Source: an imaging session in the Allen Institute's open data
# Inhibitory neurons in the visual cortex of a mouse that would not play

This mouse was supposed to lick for water whenever a flashing picture changed. After five free rewards at the start, it did so once in 351 chances. It spent the hour fidgeting, settling into stillness and stirring again, while 600 inhibitory neurons in its primary visual cortex were recorded. The failed task left a clear view of what vision and internal state do to cortical inhibition when almost no licking or reward is involved.

Two things stand out. Most of these visual cortical neurons were more active in front of a blank grey screen than in front of pictures, and their response to a missing picture looks like the first second of recovery from that suppression. And a fifth of the cells, concentrated near the cortical surface, did the opposite of the majority when the mouse came to rest: they grew more active over about half a minute.

## The cells and the experiment

Cortical inhibitory neurons fall into a few families. Parvalbumin cells inhibit the bodies of excitatory neurons. Somatostatin cells inhibit their dendrites, and also other inhibitory cells. VIP cells mainly inhibit somatostatin cells. Neurogliaform cells, common in layer 1, spread slow inhibition through the tissue around them. Here the calcium indicator jGCaMP8s was targeted to all inhibitory neurons, so any assignment of a cell to a family is a guess.

The cells lay in eight planes, 37 to 329 µm deep, spanning roughly layers 1 to 3 of a column 400 µm wide. Each was sampled 9.5 times a second. Activity is mostly given as ΔF/F, the percentage rise in fluorescence above a cell's baseline, and differences in it as points.

The six-month-old male saw five minutes of grey, an hour of flashed natural pictures, five more minutes of grey and a short repeated film. Each picture appeared for 0.25 s every 0.75 s and repeated at least ten times before another of the eight replaced it. On 184 occasions a flash was omitted. By protocol these were the pictures used in training, and so presumably familiar.

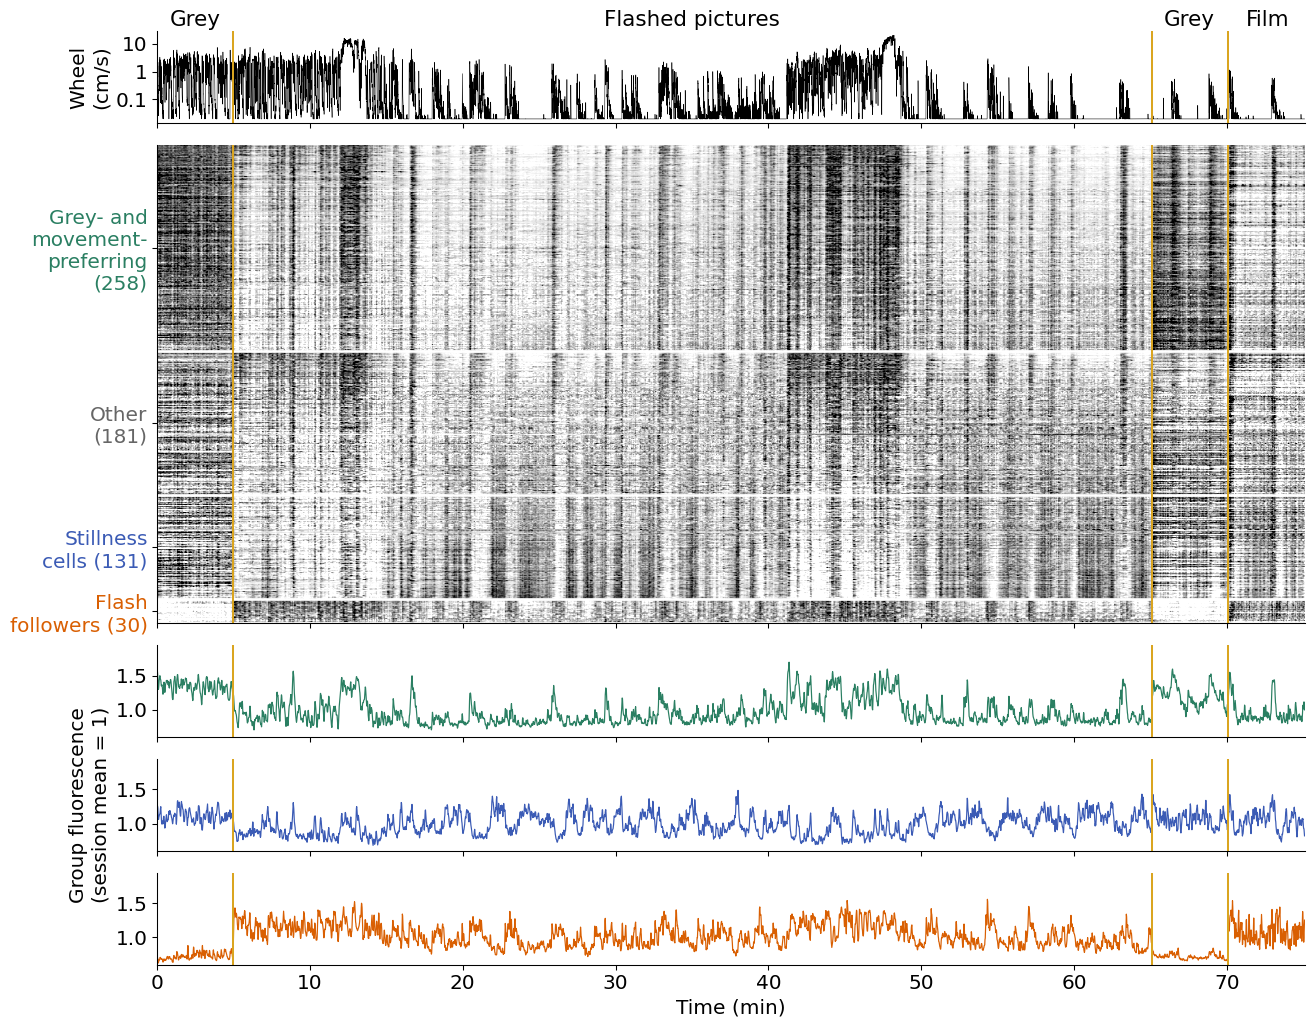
The figure shows the whole session, one row per cell, darker meaning more active. The mouse was restless for the first quarter of an hour and again around minutes 41 to 49, but seldom truly ran. Below, "moving" means within 2 s of a wheel movement (40% of the picture hour), and "still" means more than 20 s after one (33%). The named groups are convenient cuts through a continuous population.

## 1. Pictures turn most inhibitory cells down

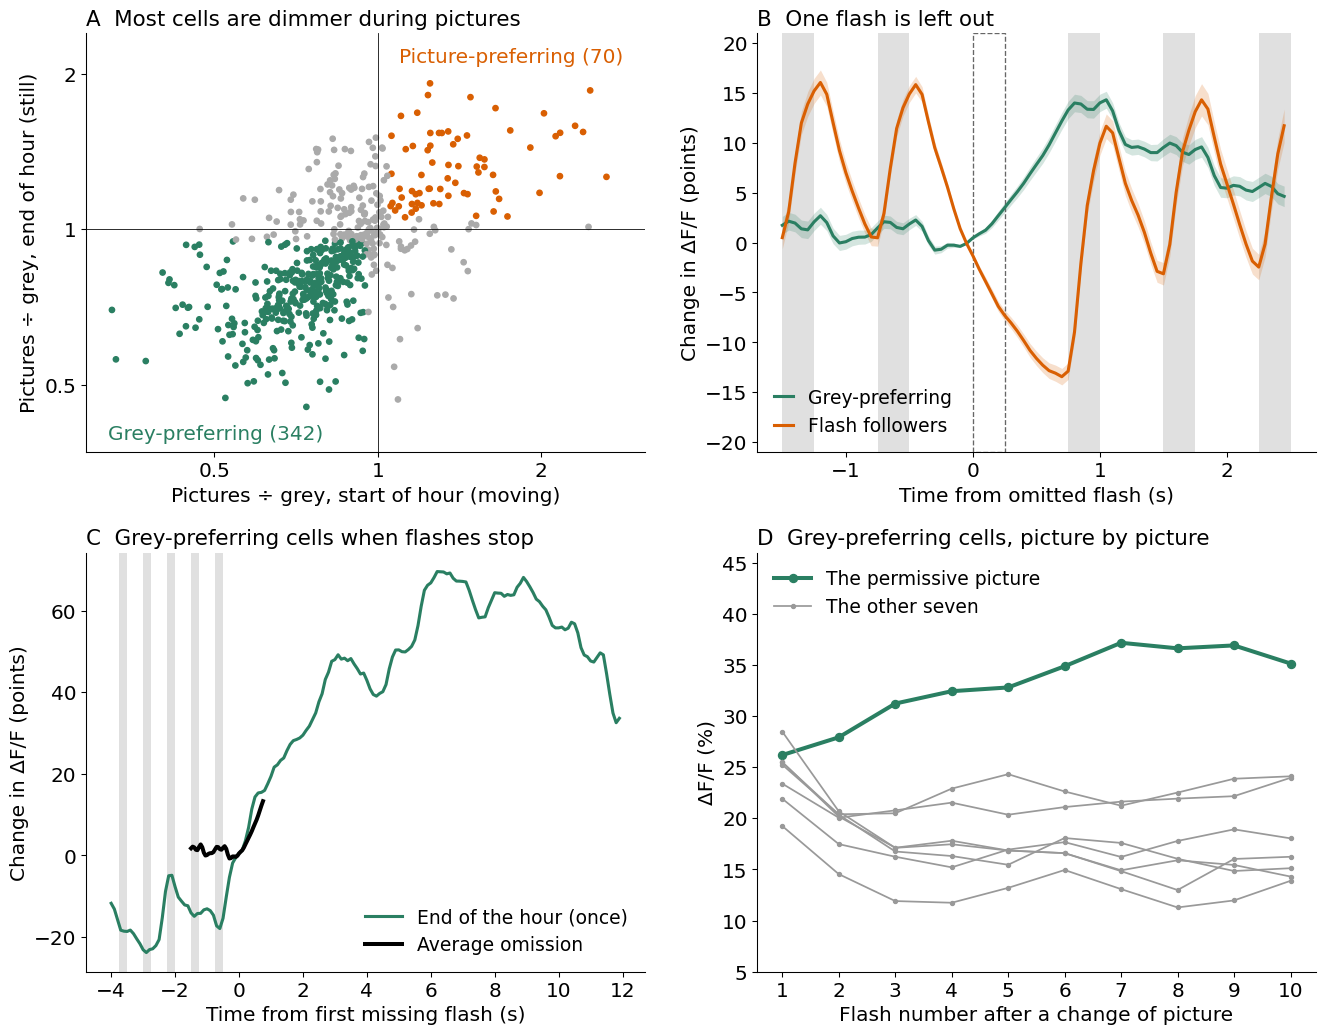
The picture hour bordered on grey twice: at its start, when the mouse was moving, and at its end, when it was still. At both borders, with movement matched, 342 cells (57%) were at least 5% dimmer during pictures, typically by about a quarter (14% before subtracting light from the surrounding tissue). Only 70 cells (12%) were brighter by the same criterion, typically by about 30% (panel A). Call them grey-preferring and picture-preferring. Grey-preferring cells made up 40–70% of every plane.

The median cell of the whole population was 18% dimmer during pictures at the first border and 13% at the second. No comparable step within the hour exceeded 10%, although in the second restless spell the median cell came within about 5% of its level on the opening grey. Fading of the indicator cannot explain the dimming, because the cells brightened when the pictures ended. Nor can blood flow explain it all: the surrounding tissue darkened by 5–7%, but these cell bodies dimmed further while picture-preferring neighbours brightened. The film also lowered 92% of grey-preferring cells, and 82% of cells picked independently, at the first border alone.

Thirty picture-preferring cells, 5% of the population, also preferred movement. These "flash followers" rose by about 14 points at every repeated flash, against less than one point in grey-preferring cells. They lay at a median depth of 218 µm, and none was in the top plane.

Other work suggests a mechanism. Somatostatin cells favour high contrast, which suppresses VIP cells (Millman et al., 2020, eLife), and in auditory cortex they restrain the sensory responses of layer 1 interneurons (Abs et al., 2018, Neuron). The flash followers may be somatostatin cells that hold down many of the rest. In a survey of molecularly identified cells, visual stimuli predominantly excited four of five inhibitory subclasses (Bugeon et al., 2022, Nature). But that survey measured brief responses, and a third to a half of the cells here also rose briefly at repeated flashes. What fell was the sustained level, perhaps because prolonged repetition lowers the local excitation on which all these families draw.

## 2. The omission response looks like recovery from suppression

When a flash was left out, 378 cells (63%) rose significantly and 85 (14%) fell. Grey-preferring cells climbed almost linearly, gaining 12 points by the time the next picture arrived, while flash followers lost 13 (panel B). The climb occurred on 83% of omissions, and the wheel did not speed up with it. It measured 13 points in the moving mouse and 9 in the still one.

Such ramps are known from VIP cells in mice performing this task with familiar pictures (Garrett et al., 2020, eLife), where they might signal a violated expectation. Here they appeared without task performance, and in more cells than the VIP family is likely to supply.

Two observations favour a plainer reading. First, a cell's preference for minutes of grey predicted its response to one missing flash, with a rank correlation of 0.70. Of the 342 grey-preferring cells, 286 rose during omissions and five fell. Second, when the pictures ended for good, these cells set off along much the same slope and kept going (panel C). They reached about 60 points, five times the omission response, after four to ten seconds, with the wheel at rest. They eased back afterwards but stayed elevated through the five minutes of grey.

The cells therefore seem to need several seconds to recover from the pictures, and the usual half-second gap never allows it. An omission gives them a little longer. This does not exclude an added expectation signal: the rhythm of the flashes was never varied, and the hour's single ending may itself have roused the mouse.

## 3. One picture lets the suppressed cells recover

The eight pictures were far from equal. After allowing for movement, seven held the grey-preferring cells at 12–25% ΔF/F, while one let them reach 38%. This permissive picture was the best of the eight for 279 of the 342 cells, and it led in both halves of the hour and in both behavioural states.

Its effect built slowly. Activity climbed for about seven flashes, or five seconds, whereas under the other pictures it fell within two or three flashes and stayed down (panel D). The climb appeared in 36 of the picture's 46 runs, against 31% of runs of the others. The more a cell preferred grey, the more it preferred this picture (rank correlation about 0.5). Even so, the picture only went part of the way: in the still mouse these cells sat at 8% under the other pictures, 22% under this one and 47% on grey.

What looks like shared tuning for one scene is thus probably weaker suppression. The picture might offer little contrast in the part of the visual field that this column serves, though the pictures were not available to check.

The evidence that flash followers do the suppressing is weak. The permissive picture was their second-weakest stimulus, but their weakest brought no comparable release. Across the eight pictures the two groups were only loosely opposed (correlation −0.48, not significant). From flash to flash they were nearly unrelated in both states, and a mild opposition (−0.26) emerged only in the moving mouse after allowing for its speed. These 30 cells alone do not account for the suppression.

## 4. A mostly superficial group rises as the mouse settles

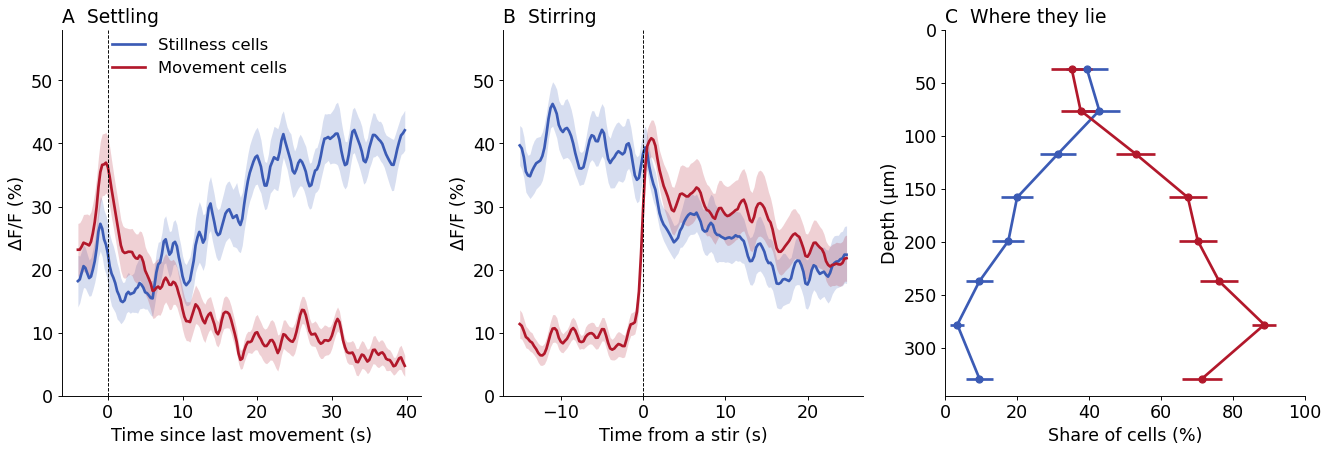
Behavioural state divided the population a second way. Beyond what chance alignment would give, 376 cells (63%) were more active during movement and 131 (22%) during stillness. Each cell's preference was stable between the two halves of the hour (correlation 0.90).

The exchange between them was slow. Over 18 long rests, movement cells peaked briefly with the last movement, then sank from 25% to 7% ΔF/F and were halfway there after about 10 s. Stillness cells rose on average from 17% to 40%, reaching halfway after about 17 s and levelling off by 30 s (panel A). They rose in 16 of the 18 rests. These figures come from cells chosen in the other half of the hour, so selection does not produce them.

Very little was needed to reverse the exchange. The mouse stirred from rest 24 times, typically 90 s apart, with a net advance of about half a centimetre in the following ten seconds. Each time the movement cells jumped, on average from 9% to 39% within two seconds. Stillness cells fell after 18 of the 24 stirs, from 40% to about 23%, mostly within three seconds, and stayed low for at least 20 s (panel B).

Depth strongly shifted the balance (panel C). Stillness cells were 41% of the population in the two shallowest planes (61 of 148) and 6% in the two deepest (9 of 152). Movement cells went from 36% to 82%. The gradient was also present in the brightest cells and in uncorrected fluorescence. Blood flow is an unlikely cause, since superficial stillness cells brightened while the tissue around them did not. The focus drifted by no more than 1.5 µm from start to end, though passing shifts with posture were not measured.

The slow time course could reflect a fading neuromodulator such as acetylcholine, but the mouse itself also settled slowly: a faint creep of the wheel died away over the same half minute. Bugeon and colleagues found that inhibitory subtypes active at rest express more inhibitory acetylcholine receptors. Those subtypes included parvalbumin basket cells, but also one kind of neurogliaform cell and a putative layer 1 VIP cell, and the last two would fit the depths seen here. In that survey, however, rest-active subtypes generally sent less of their axon into layer 1, so these superficial cell bodies need not inhibit superficial dendrites.

Stillness cells were not simply switched off by movement. They were more active during real running (23%) than during fidgeting (13%). Across two stirs on the final grey, 70% kept their preference, but during the film's two stirs, one coinciding with its onset, most rose with everyone else. Their activity probably combines a slow dependence on state with excitation that the whole network shares.

## 5. Stillness halves the flash response but spares its content

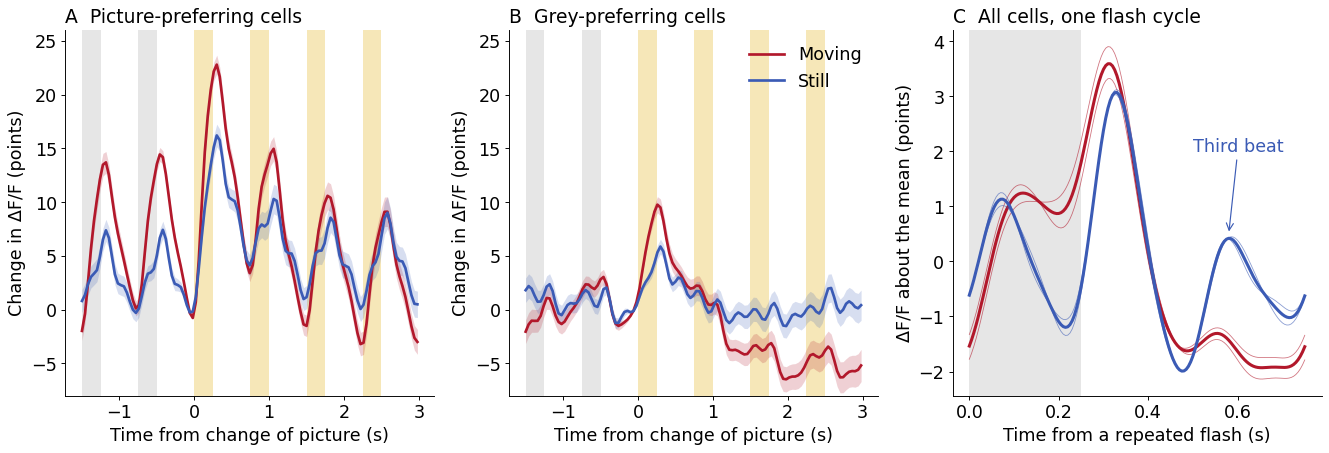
Picture-preferring cells answered a repeated flash with 11 points in the moving mouse and 5 in the still one (panel A; yellow marks the new picture). Over the hour this could be mistaken for habituation, since the response fell from 12 points in the first ten minutes to 6 in the long quiet stretch that followed. But it returned to 14 in the second restless spell, then fell to 6.5 again. The response followed state, with no sign of lasting fatigue.

Adaptation over seconds was strong. A changed picture drew a larger response than a repeated one in 484 cells (81%), and a smaller response in just one. Picture-preferring cells gave 21 points to a change when moving and 15 when still, about ten points above their repeat response in either state. Even grey-preferring cells were briefly excited, by 9 and 5 points respectively (panel B). Within a flash or two the extra response was gone. The likely source is excitatory input that has adapted to the old picture but not to the new. In the majority, a new picture thus usually brings brief excitation before sustained suppression.

Once a picture had repeated a few times, the population identified it on more than 99% of held-out flashes in both states, where chance is 12.5%. On its first flash the score was 72% when moving and 50% when still. For repeats, the flash followers alone scored 95% when moving and 94% when still, against about 60% for 30 random grey-preferring cells. The mouse's failure to respond therefore did not come from pictures or their changes failing to reach this cortex.

## 6. In stillness the flash leaves an echo

State also changed the shape of the population's average response. In the moving mouse, activity rose with the flash, peaked just after it ended and subsided. In the still mouse it broke into three beats, at about 0.08, 0.33 and 0.58 s (panel C; thin lines show two halves of the data). The first two follow the picture's appearance and disappearance. The third arrives when nothing is happening on the screen.

This 4 Hz component was small, but it grew from 0.9 points during movement to 1.4 in stillness, and did so for all eight pictures. Its share of the variance in the average waveform rose from 13% to 66%, mostly because the slower part of the response shrank. In stillness, 85% of cells beat within about 30 ms of the common phase. The surrounding mesh of fine processes carried the same rhythm, but the cell bodies kept about 60% of theirs when that signal was fully subtracted.

Familiar stimuli are known to evoke oscillations near 5 Hz in mouse visual cortex (Gao et al., 2021, Journal of Neuroscience). The third beat may be a rebound in the same circuitry, possibly involving the thalamus. The flash itself favours this frequency, however, because its onset and offset are a quarter of a second apart. When the next flash was omitted, the cell bodies showed no reliable fourth beat. This is a heavily damped echo, with no evidence of a self-sustaining rhythm locked to the flashes.

## 7. Activity is dense, slow and shared across the column

These cells rarely produced the isolated transients typical of excitatory neurons. The median cell spent 40% of the picture hour clearly above its own floor, and its fluctuations stayed correlated for about ten seconds. Only 6% had the strongly skewed activity (skewness above 2) that marks rare, large events. Most probably fire continuously and vary their rate.

They also varied together. The median pair correlated at 0.24 (0.18 with the surrounding signal fully subtracted), and just two population patterns accounted for 46% of the variance in held-out data. One raised nine cells in ten together, and the other set stillness cells against movement cells. Pairs correlated at about 0.4 within either group and 0.01 between groups, as expected if common excitation and opposite state dependence cancel. The pattern of pairings during pictures resembled that on the final grey screen and during the film (0.68 and 0.69), and less so on the opening grey (0.46), when the mouse never settled.

Sideways distance hardly mattered. Cells in one plane correlated at 0.30 when 20–60 µm apart and at 0.28 when more than 250 µm apart, while cells separated by over 210 µm in depth correlated at 0.17. About ten pairs may be one cell seen in two adjacent planes, too few to affect these figures. At this scale inhibition was organised by depth far more than by neighbourhood, which would follow if widespread inputs act on cell types that occupy different layers.

## What this session adds

In this mouse, pictures lowered the sustained activity of most recorded inhibitory cells and drove a small, informative minority. Rest lowered the deeper majority and slowly recruited a mostly superficial group. Both processes outlasted a flash cycle many times over, so a cell's activity at any moment reflected the last several seconds of vision and how far the mouse had settled.

These are correlations from one column on one day. Arousal was inferred from the wheel without a pupil measurement, so stillness could include drowsiness. Calcium also reports some families better than others, and fewer active inhibitory cells need not mean less inhibition of excitatory neurons, which were not recorded. Molecular identification of these same cells would test the two main guesses: that the flash followers are somatostatin cells, and that the superficial stillness cells are largely neurogliaform or layer 1 VIP cells.

